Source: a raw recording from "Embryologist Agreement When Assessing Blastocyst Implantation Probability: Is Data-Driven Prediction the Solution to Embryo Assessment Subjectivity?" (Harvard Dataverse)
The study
Embryologists and a model graded videos of human IVF embryos for implantation probability, and three embryologists gave Gardner scores. There are no treatment or control groups. This embryo's grade and outcome are not given.

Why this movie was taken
It is one recording of a collection made for embryo grading, not chosen for any particular event. It shows one living human embryo in a round microwell of a time-lapse incubator (EmbryoScope-type, inferred). Grey is label-free transmitted light at one focal plane; the large ring is the well wall. There are 197 frames, about 15.1 min apart (slightly uneven), from 18.9 h to 68.2 h on the instrument's clock; frame 100 = 43.8 h. Clock zero is not stated (inferred: insemination). This recording starts later and ends earlier than most in the set. No stimulus is recorded; insemination method and culture conditions are unknown. Pixel size is not recorded. The movie comes from a compressed MP4, shrunk from 500 to 360 px, with corner labels blanked, one fixed linear contrast and no registration. Abrupt whole-field changes of position, focus or brightness are probably from the instrument or dish handling.

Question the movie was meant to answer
How does this embryo's appearance change over the recorded period, when do any changes occur, and are there features an observer might use in grading it?

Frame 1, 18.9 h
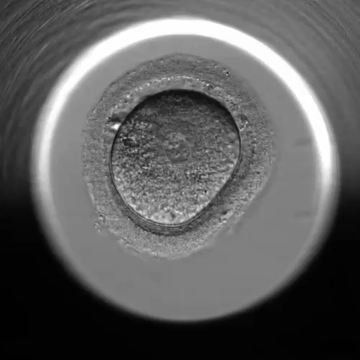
This is a human egg at the one-cell stage, enclosed in the zona pellucida, the glycoprotein coat that will hold its daughter cells together. The granular layer around it is broad but similar in width to that of three other embryos in this set, so it is probably ordinary zona in this optical contrast, although some adhering corona material cannot be excluded. After fertilization, the egg finishes meiosis and the maternal and paternal genomes are packaged in separate pronuclei. These replicate their DNA and are drawn together by microtubules, then their envelopes break down before the first mitosis. Cleavage then divides the stored cytoplasm without growth, running largely on maternal RNA and protein. In other human embryos low-level transcription already begins at the one-cell stage (PMC8826644), but the embryo's own genome takes over mainly around the four- to eight-cell stage. The recording can test when these divisions occur, how equal the cells are and how much fragmentation appears, all features used in grading.

At 18.9 h the cell is undivided. Near its centre, a faint, smooth-edged round body excludes the coarse cytoplasmic granules, with a less distinct area beside it. These are probably apposed pronuclei, though I cannot count two with confidence in this single plane. The cytoplasm is granular, with a darker, coarser patch to one side, perhaps clustered organelles. The cell is somewhat tapered and nearly fills its coat, leaving little perivitelline space. No polar body is clearly identifiable.

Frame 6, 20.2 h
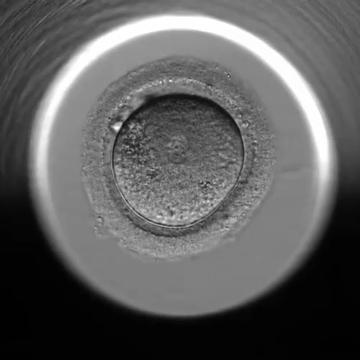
The zygote is still in its first cell cycle, and its main change is in shape. It has relaxed from a tapered outline into a nearly round one, most clearly by filling out its flattened lower side, while the perivitelline space has widened a little beside the small refractile body. This probably reflects a change in cortical actomyosin tension that lets the cell round up and shift inside its coat, since its diameter hardly changes. Soft-edged material now shows in the widened space; this and the refractile body could be polar bodies, but neither is sharp enough to identify.

The round, granule-poor bodies remain near the centre, so the probable pronuclei have not visibly broken down, and no furrow has formed. The coarse granules persist on the same side but gather into more distinct clumps, including a small one on the opposite side. Organelles are probably being moved along the cytoskeleton, although a slight rotation or focus change could contribute.

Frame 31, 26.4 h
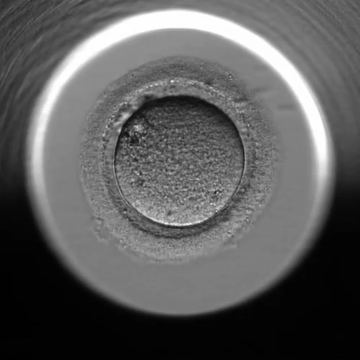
The zygote has left interphase and entered its first mitosis. The central granule-poor bodies persist through 24.9 h, and by 24.4 to 24.9 h they resolve as two neighbouring rounded areas dotted with small spots, probably nucleolar precursor bodies. This strengthens the earlier reading of two apposed pronuclei. By 25.2 h, one frame later, both are gone and evenly granular cytoplasm fills their place, still so at 26.4 h. Rising CDK1 activity probably disassembled their lamina and envelopes, letting organelles enter the cleared zone and microtubules reach both parental chromosome sets. Defocus alone is unlikely, because the cell border and peripheral granules stay sharp.

Before this, between 20.7 and 21.7 h, a small membrane-bound round body shows in the perivitelline space near the refractile one and then farther along the egg surface, before losing its outline by 22.2 h. It is probably a polar body, which can creep or change shape at this stage (PMC11989818), or a brief bleb.

The spindle and chromosomes cannot be seen without a label, and no furrow has formed. The cell becomes slightly more circular, mostly before the pronuclei vanish, so slow relaxation explains this at least as well as mitotic stiffening of the cortex. The coarse granules on one side have drawn into a tighter clump near the cortex, so organelles remain unevenly distributed before division. In other human embryos, cleavage follows pronuclear breakdown by about three hours on average (PMC5216285).

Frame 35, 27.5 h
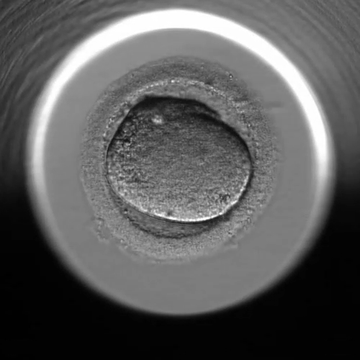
The zygote has begun to change shape for its first cleavage, but is still one cell. It stays nearly round through 26.9 h and broadens only slightly by 27.2 h. By 27.5 h it is clearly elongated, with a flattened lower side and a stepped indentation along the upper margin. This abrupt change probably marks anaphase or early cytokinesis: spindle elongation and stiffening at the equator, where RhoA-driven actomyosin contracts, push the poles outward. The step could be the first sign of a furrow or a surface ruffle, since no matching notch or partition is visible opposite.

Before the shape change, the central cytoplasm becomes finer-grained by 27.2 h, while the coarse granules spread from their tight clump along one end of the cell. Growing microtubule asters may be excluding and redistributing organelles, although focus could contribute. The timing, about two to three hours after pronuclear breakdown, fits the expected mitosis. The granules could therefore be shared unequally if the cell divides across its long axis.

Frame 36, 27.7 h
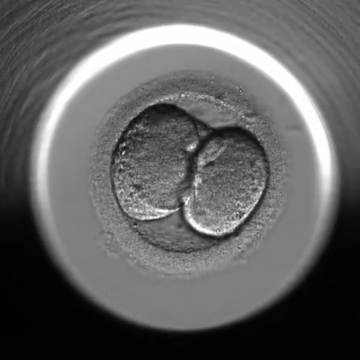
The zygote has completed most or all of its first cleavage, becoming a two-cell embryo within one frame interval of about 15 minutes. An actomyosin ring probably drew the cortex inward while new membrane was added along the furrow. A continuous dark boundary now separates two rounded cells, with deep clefts at both ends, though a residual midbody bridge could not be resolved. The furrow lies near the earlier stepped indentation, supporting its reading as early furrowing.

The blastomeres are similar in size, one perhaps slightly larger in this plane. The coarse granules stay mostly along the outer cortex of the cell that inherited the granule-rich end, with only a few in its sister, so this cytoplasm was shared unequally, as suspected.

Small bodies sit at the cleft, and an oval outline overlies the second cell beside it. These may be polar bodies, small fragments or membrane folds; fragmentation otherwise looks slight. No nuclei are distinguishable yet.

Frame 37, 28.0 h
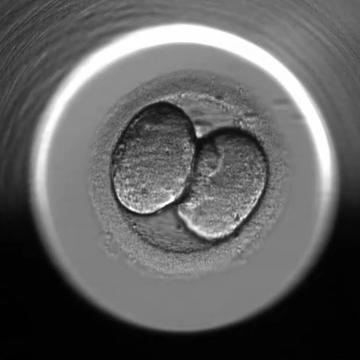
The two daughter cells are resolving their shapes after cytokinesis, and the embryo stays at two cells. The granule-rich blastomere has lost its flattened lower edge and the web of membrane that bridged the upper cleft, becoming a smooth oval with a complete outline. Its furrow cortex is probably relaxing as RhoA activity and the contractile ring dissipate, letting even cortical tension smooth the surface. Abscission may be under way, but a midbody still cannot be resolved.

Its sister is less settled: the edge facing the contact is uneven, and the oval outline there has reshaped into a broader, curved lobe. Such rapid change favours a membrane fold or cortical bleb over a polar body, although overlap between the cells could contribute. Whether it is reabsorbed or pinches off will determine whether it counts as fragmentation.

The coarse granules along the outer cortex are less conspicuous, probably dispersing inward or moving out of focus. The blastomeres remain similar in size, without discernible nuclei.

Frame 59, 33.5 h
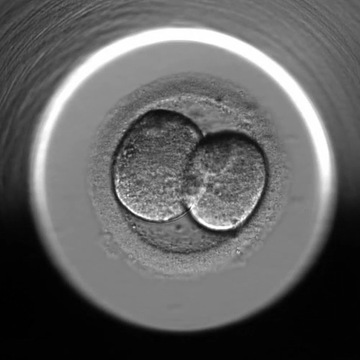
The embryo stays at two cells and settles into its second interphase, first calming its cortex and then pressing its daughters together. Clear, rounded blebs protrude at the lower cleft from 28.2 to 29.0 h and are gone by 29.2 h, so they were probably reabsorbed or flattened rather than becoming lasting fragments. Rounded bodies overlying the granule-rich cell near the contact, and a small body in the upper cleft, are visible from 28.2 to 29.5 h and lose their outlines by 29.7 h; these are probably more post-division lobes, although a polar body leaving the focal plane could explain the upper one.

By 28.7 to 29.0 h a long, nearly straight contact has replaced the open lower cleft, and by 30.7 h it has become curved or overlapping. Falling cortical tension after mitosis, together with E-cadherin adhesion, probably drives this spreading. A thin crescent remains under the granule-rich cell. A curved outline in the sister is clear from 30.7 h and persists to 33.5 h, making a purely transient bleb less likely; it could be a fold, overlapping membrane or an overlying polar body.

In the granule-rich cell, a faint round area with small spots is visible at 30.7 h and again at 32.0 to 32.5 h, probably a re-formed nucleus with nucleolar precursor bodies. The coarse granules are again clustered at its outer cortex from 28.2 h, so their brief fading was probably focus, not dispersal.

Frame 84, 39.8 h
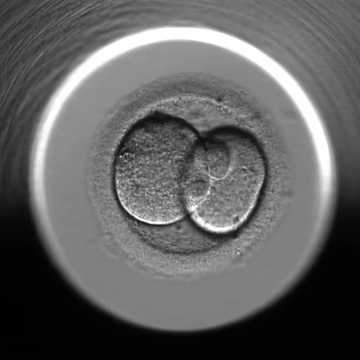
The two-cell embryo spends most of this interval in a quiet interphase, then both blastomeres change shape, probably as they enter their second mitosis. Their outlines hold steady to about 38.3 h. From 38.5 h the two cells overlap more widely, and the thin crescent beneath the granule-rich cell fades by about 39.0 h. By 39.8 h this cell is rounder, with a small peak at its upper edge, while its sister lengthens. About 12 hours after first cleavage, this fits rising cortical actomyosin tension before division, although neither cell has a furrow. Several central spots in the sister, possibly nucleolar, are reduced to one dark spot by 38.8 h, and that too is gone at 39.8 h. Its nuclear envelope may have broken down, but the last spot could be an ordinary organelle, and changed focus or tilt could also hide it.

The shape change also clarifies the contact. The long curved outline joins the granule-rich cell's lower margin, favouring overlapping blastomeres over a membrane fold. A larger rounded body lies at the upper cleft and a smaller one below it. The upper arc has persisted since about 30.7 h, so these are probably polar bodies or fragments rather than transient blebs.

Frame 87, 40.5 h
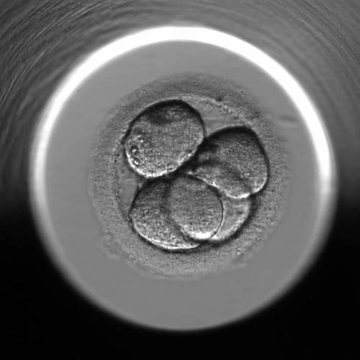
The embryo completes its second round of cleavage, passing from two to four cells in about 45 minutes, with the blastomeres dividing one after the other. The granule-poor sister splits first, by 40.0 h, supporting the reading that it had already entered mitosis. The granule-rich cell is still whole then; it lengthens by 40.3 h, its outer side flattening and slightly indenting, and is two cells by 40.5 h. Each cell probably runs its own CDK1 clock, so this short stagger reflects a small difference in mitotic timing. Ranges proposed as favourable in other human embryos are a two-cell stage of at most 11.9 h and a three-cell stage of at most 0.76 h (PMC5216285). Here they last about 12.3 h and 0.5 h, so the stagger is comfortably brief while the two-cell stage sits just past the upper limit.

The coarse granules stay mainly with the upper daughter of the granule-rich cell, so this cytoplasm is again shared unequally. The four cells look similar in size, though two overlap heavily, and fragmentation appears slight. The upper rounded body at the cleft loses its distinct outline as the sister divides, weakening its identification as a polar body or lasting fragment.

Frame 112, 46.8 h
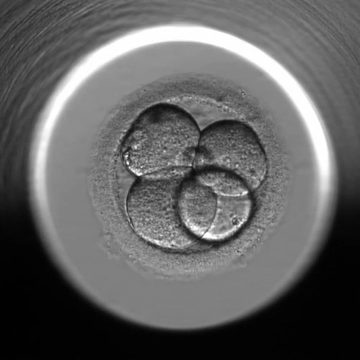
The embryo is in its third interphase. It stays at four cells, and nearly all the visible change comes in the first hour. By 41.5 h the rounded post-mitotic blastomeres have spread against one another, replacing the gaps between them with broad contacts, and the lower contact on the granule-rich side becomes visibly overlapping by 42.5 h. As after first cleavage, cortical relaxation and E-cadherin adhesion probably drive this. It is not compaction, since each cell keeps its own outline.

Three blastomeres lie side by side, while the fourth lies at another depth and overlaps two of them, suggesting a roughly tetrahedral packing. The cells remain similar in size, and most of the coarse granules stay with one blastomere.

A small round body shows at the central junction as a dark arc from about 41.0 h and more clearly from 42.5 h, so a polar body or fragment again looks plausible near the old cleft. A tiny refractile body in the fourth cell may come from the small granule clump its lineage took at first cleavage, since refractile bodies made in the human oocyte persist through cleavage (PMC7571684); its continuity through the last division cannot be followed, and a vacuole remains possible. No nuclei are clear; DNA replication and the onset of major genome activation are probable here but invisible.

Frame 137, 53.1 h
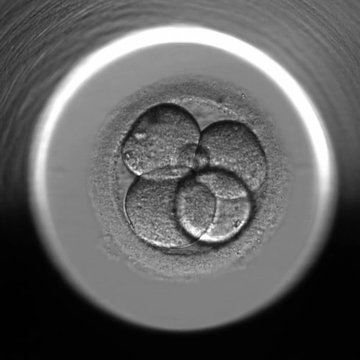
The embryo remains in its third interphase, a long pause in which the four blastomeres probably copy their DNA and prepare for division while their cortices stay relaxed. No cell divides or visibly rounds up, and the broad contacts and overlaps hold steady. Four cells have now persisted for about 12.5 hours, close to the length of the two-cell stage, so the next divisions are probably near.

The granule-rich blastomere shows a faint round area near its centre with small spots from about 50.1 h and still at 53.1 h, probably its intact nucleus with nucleolar precursor bodies, although its edge is weak. This agrees with the cell still being in interphase. Its cortical granules become less conspicuous by 53.1 h, while a compact bright patch stands out farther along the same side from about 51.3 h. Organelles may be redistributing, or a small focus shift may be revealing others.

The small round body at the central junction is more distinctly outlined from 48.8 h, strengthening its reading as a lasting polar body or fragment. No substantial new fragmentation appears.

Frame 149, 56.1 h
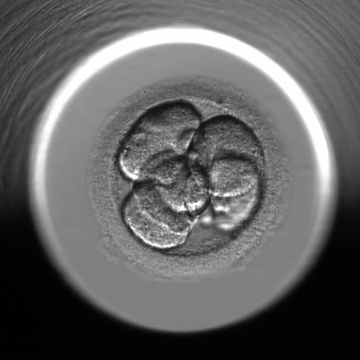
The embryo has ended its long third interphase and begun its third round of cleavage. Four cells keep broad contacts through 55.6 h. At 55.9 h, about 15 hours after the second round, the overlapping fourth cell is the first to cleave: its smooth circle is drawn in along its free lower side by a deep, bright-edged furrow, while the other three cells are still whole. By 56.1 h the lower blastomere on the granule-rich side has also given way to smaller, partly overlapping compartments. Actomyosin rings have probably cut through both, with spindle elongation repacking the neighbours. I count at least five cells, perhaps six or more, but overlap prevents a firm number.

The granule-rich blastomere has lengthened and gained an angular corner, so it may be approaching division or simply being pushed by its neighbours. The new surfaces are ruffled and lobed, and small bright, defocused bodies lie beside a newly opened space under the coat. As after first cleavage, these may be transient blebs; if they persist, they would count as fragmentation. An arc at the upper contact is probably the long-lived round body, displaced by the divisions.

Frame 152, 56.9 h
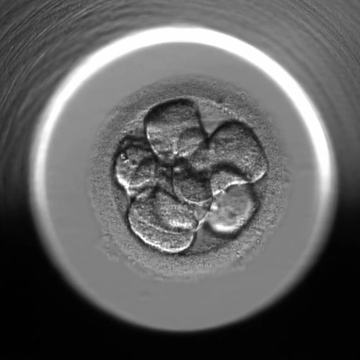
The embryo is finishing its third round of cleavage, as the granule-rich blastomere follows its neighbours and divides between 56.1 and 56.4 h. A cleft now separates an upper daughter from a side daughter, so its earlier lengthening was probably anaphase. The bright granules pass mainly to the side daughter, the third unequal sharing. That cell's margin turns lobed and ruffled by 56.6 h and remains so, whereas its sister is smooth, perhaps because its cortex is still blebbing or small fragments are being shed.

On the opposite side, a ring-shaped bleb appears at 56.4 h and is gone by 56.6 h. By 56.9 h, the blurred bright area there has become a rounded, smooth-edged cell with a notch beside the upper neighbour. The bright bodies noted at 56.1 h were therefore probably the ruffled surface of a deeper blastomere, not fragments. The notch could mark a new furrow or simple rounding. I count about seven cells, possibly eight; overlap prevents certainty. The arc seen through the upper daughter is still probably the long-lived round body.

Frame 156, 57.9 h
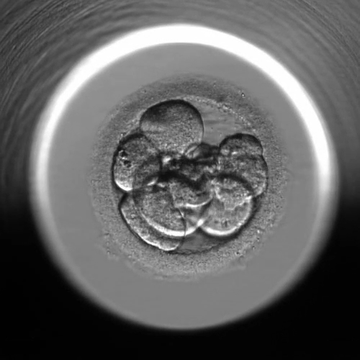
The embryo has probably finished its third round of cleavage, and its newest daughters now calm their cortices. Between 56.9 and 57.1 h, the large smooth cell beside the upper daughter loses its inward extension, leaving a rounded outer cell separated by a gap from a new central compartment. The earlier notch was therefore probably a furrow. I estimate about eight cells, with heavy overlap, a little over an hour after this round became visible.

The outer daughter immediately blebs: its margin is lobed at 57.1 h, most irregular at 57.4 h and largely smooth by 57.9 h. Cytoplasmic pressure probably pushes membrane off a weakened cortex until actin and myosin rebuild beneath it and retract it. Bubble-like lobes in the lower overlap also disappear by 57.9 h, and the granule-rich side daughter becomes smooth, favouring transient blebbing over shedding there.

A small bump still caps the outer daughter, either a large lobe or an overlapping cell. Small bodies near the central junction could be fragments or the displaced long-lived round body.

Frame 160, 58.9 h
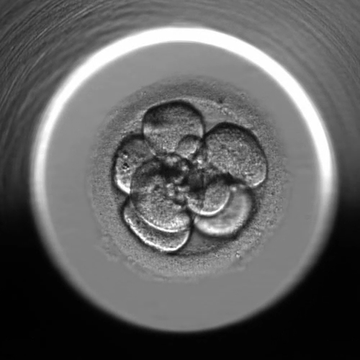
The embryo is settling after its third round of cleavage: cortices smooth and the blastomeres repack, with no new division clear. The cap on the outer daughter merges into its outline by 58.1 to 58.4 h, so it was a lobe of that cell rather than an overlapping neighbour. The cell then becomes a smooth ovoid and shifts into the gap, touching the upper daughter by 58.9 h. Actomyosin probably first pulled in the lobe, then relaxed as adhesion drew the neighbours together.

The central compartment reshapes into a rounded body over the blurred lower cell, with a dark arc dividing its surface that may be overlap or a furrow. I can outline seven cells; an eighth is probable but obscured.

A round body beside the upper daughter sharpens into a nearly full circle, probably the displaced long-lived body. It is roughly half as wide as the outer daughter, which is large for a polar body and makes a fragment more likely. Small beads now gather at the central junction. If they persist rather than retract like the earlier blebs, they would count as modest fragmentation.

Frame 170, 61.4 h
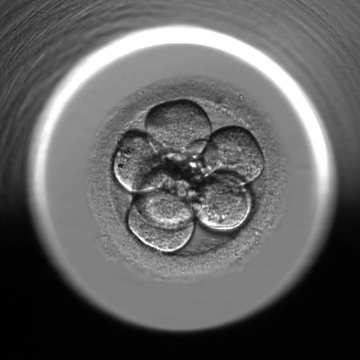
The embryo has entered another interphase, and its blastomeres relax and spread against one another without dividing. Most of the repacking is over by 60.2 h: the central rounded cell slides outward until it nearly covers the blurred, deeper cell, while the upper daughter broadens against its neighbours and the granule-rich side daughter overlaps the large lower cell more. As after earlier cleavages, falling cortical tension and cadherin adhesion probably drive this. It is not compaction, because the cells keep distinct, rounded outlines.

The dark arc on the central cell leaves no partition as that cell moves, so it was probably overlap, not a furrow. Seven cells can be outlined; an eighth may still be hidden. A faint pale area in the outer daughter at 60.9 to 61.4 h could be a re-formed nucleus, but it lacks a clear edge.

The beads at the central junction outlast the earlier blebs by hours, so modest fragmentation is now likely. The round body beside the upper daughter persists as an arc, partly obscured by the neighbouring cells.

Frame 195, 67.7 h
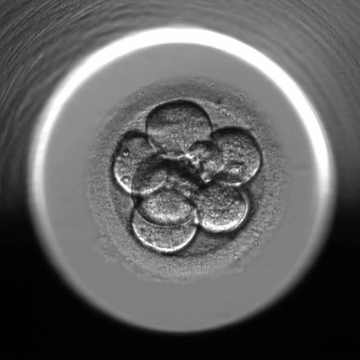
The embryo stays in interphase for the whole of these six hours. No blastomere divides or rounds up, and the distinct cell outlines show that compaction has not begun. About ten hours after the third round of cleavage, the cells are probably copying DNA and drawing increasingly on embryonic transcripts; strong junctional adhesion usually follows later in human embryos.

The clearest change is beside the upper daughter. The round body is an arc at 61.4 h, shows more of its outline from 63.4 h and, by 66.7 to 67.7 h, is a rounded, partly lobed profile over the edge of the outer daughter. At more than half that cell's width it is large for a polar body, so a fragment or partly hidden blastomere is more likely. The central beads become less distinct, perhaps through displacement or focus.

From 62.4 h a rim widens again beyond the lower cell opposite the granule-rich side. It lies where the blurred, deeper cell was being covered, so it is probably that same seventh cell showing past its neighbour and adds no evidence for an eighth. In the granule-rich side daughter, two dark spots resolve into small rings, possibly vacuoles or refractile, lipid-rich bodies inherited from the oocyte, which persist through cleavage in other human embryos (PMC7571684); focus contributes.

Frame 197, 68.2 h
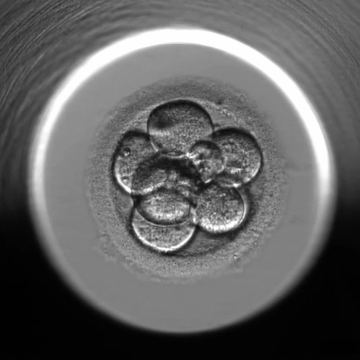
The embryo ends the recording still in interphase, with seven blastomeres that can be outlined and an eighth probable, and not yet compacted. No blastomere divides over this half hour, and each keeps a separate rounded outline, so strong junctional flattening has not begun. The changes are small: a dark area in the upper daughter becomes more compact, and the lower ring in the granule-rich side daughter fades. Organelles may be shifting along the cytoskeleton, but slight tilt or focus drift could explain both.

The lobed body beside the upper daughter and the small bodies near the centre persist, keeping modest fragmentation likely, although a partly hidden blastomere remains possible for the former.

For grading, this embryo shows first cleavage at about 27.7 h, a two-cell stage of roughly 12 hours, brief staggering in the second round, and a third round completed in a little over an hour. Fairly similar cell sizes count in its favour; the fragments and uncertain cell count are reservations. Whether it compacts or forms a blastocyst lies beyond this movie.

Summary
This human embryo divides its stored egg cytoplasm into smaller cells inside the zona pellucida without visible growth. In other human embryos, maternal products dominate the first cycles and the embryonic genome takes over mainly around four to eight cells; that handover is invisible here.

The probable pronuclei disappeared between 24.9 and 25.2 h, and the zygote became two cells by 27.7 h. The granule-poor blastomere divided by 40.0 h and its sister by 40.5 h, giving four cells. After about 15 hours, a third round began by 55.9 h, when the first furrow was visible, and was probably complete by 57.1 h, giving about eight cells.

Each round followed a similar sequence. Cells changed shape and split, some blebbed, then they relaxed and spread against their neighbours, probably as actomyosin tension fell and cadherin contacts grew. From about 58 to 68.2 h no division was clear. Blastomeres kept separate, rounded outlines, so compaction had not begun when recording ended.

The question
The movie answers the question partly. Division timing is clear: one cell (18.9 h), two (27.7 h), four (40.5 h, settled by 41.5 h), and about eight after a staggered round (55.9 to about 57.1 h). An observer could also use the disappearance of the probable pronuclei, the two-cell stage of about 12.3 hours, the three-cell stage of about half an hour, similar blastomere sizes and probable modest fragmentation (58.9 to 68.2 h). Against ranges proposed in other work (two-cell stage up to 11.9 h, three-cell stage up to 0.76 h; PMC5216285), the first is marginally long and the second brief. The granular coat is broad, but similar in width to that of three other embryos in the set, so it does not set this embryo apart.

One focal plane leaves pronuclear number, the eighth cell and the lobed body at 68.2 h uncertain; only seven blastomeres can be outlined at the end. Blastocyst features used in Gardner scoring are absent because recording stops before compaction. With no grade or outcome, implantation potential cannot be judged.

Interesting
First, the coarse granules passed mainly to one daughter at each of three rounds, although the sister lineage took a small clump at the first. They may include refractile bodies, which in human embryos form only in the oocyte, persist to the blastocyst and have served as lineage markers (PMC7571684). The granule-rich lineage was not first to divide in the second or third round, but it was not last in the third, so any link to timing is speculative. Confidence in the unequal inheritance is moderate; mitochondrial and lipid dyes with three-dimensional lineage tracking could test it.

Second, blebs appeared after the first and third rounds and many vanished within about an hour, whereas beads at the central junction outlasted them by hours. Transient cortical weakness may resemble fragmentation, so grading time could matter. Confidence is fairly high for the brief blebs, moderate for true fragments. Membrane and F-actin imaging through focus would distinguish them.

Third, a round body sits at the central junction through the four-cell stage and probably reappears beside the upper daughter until 68.2 h. At about a quarter of the zygote's diameter and half or more of a late blastomere's, it is large for a polar body; it could be a fragment or, at the end, a partly hidden blastomere. Confidence is high that it persists between 42.5 and 55.9 h, and moderate that the later body is the same one. DNA labelling and focal stacks would settle its identity.

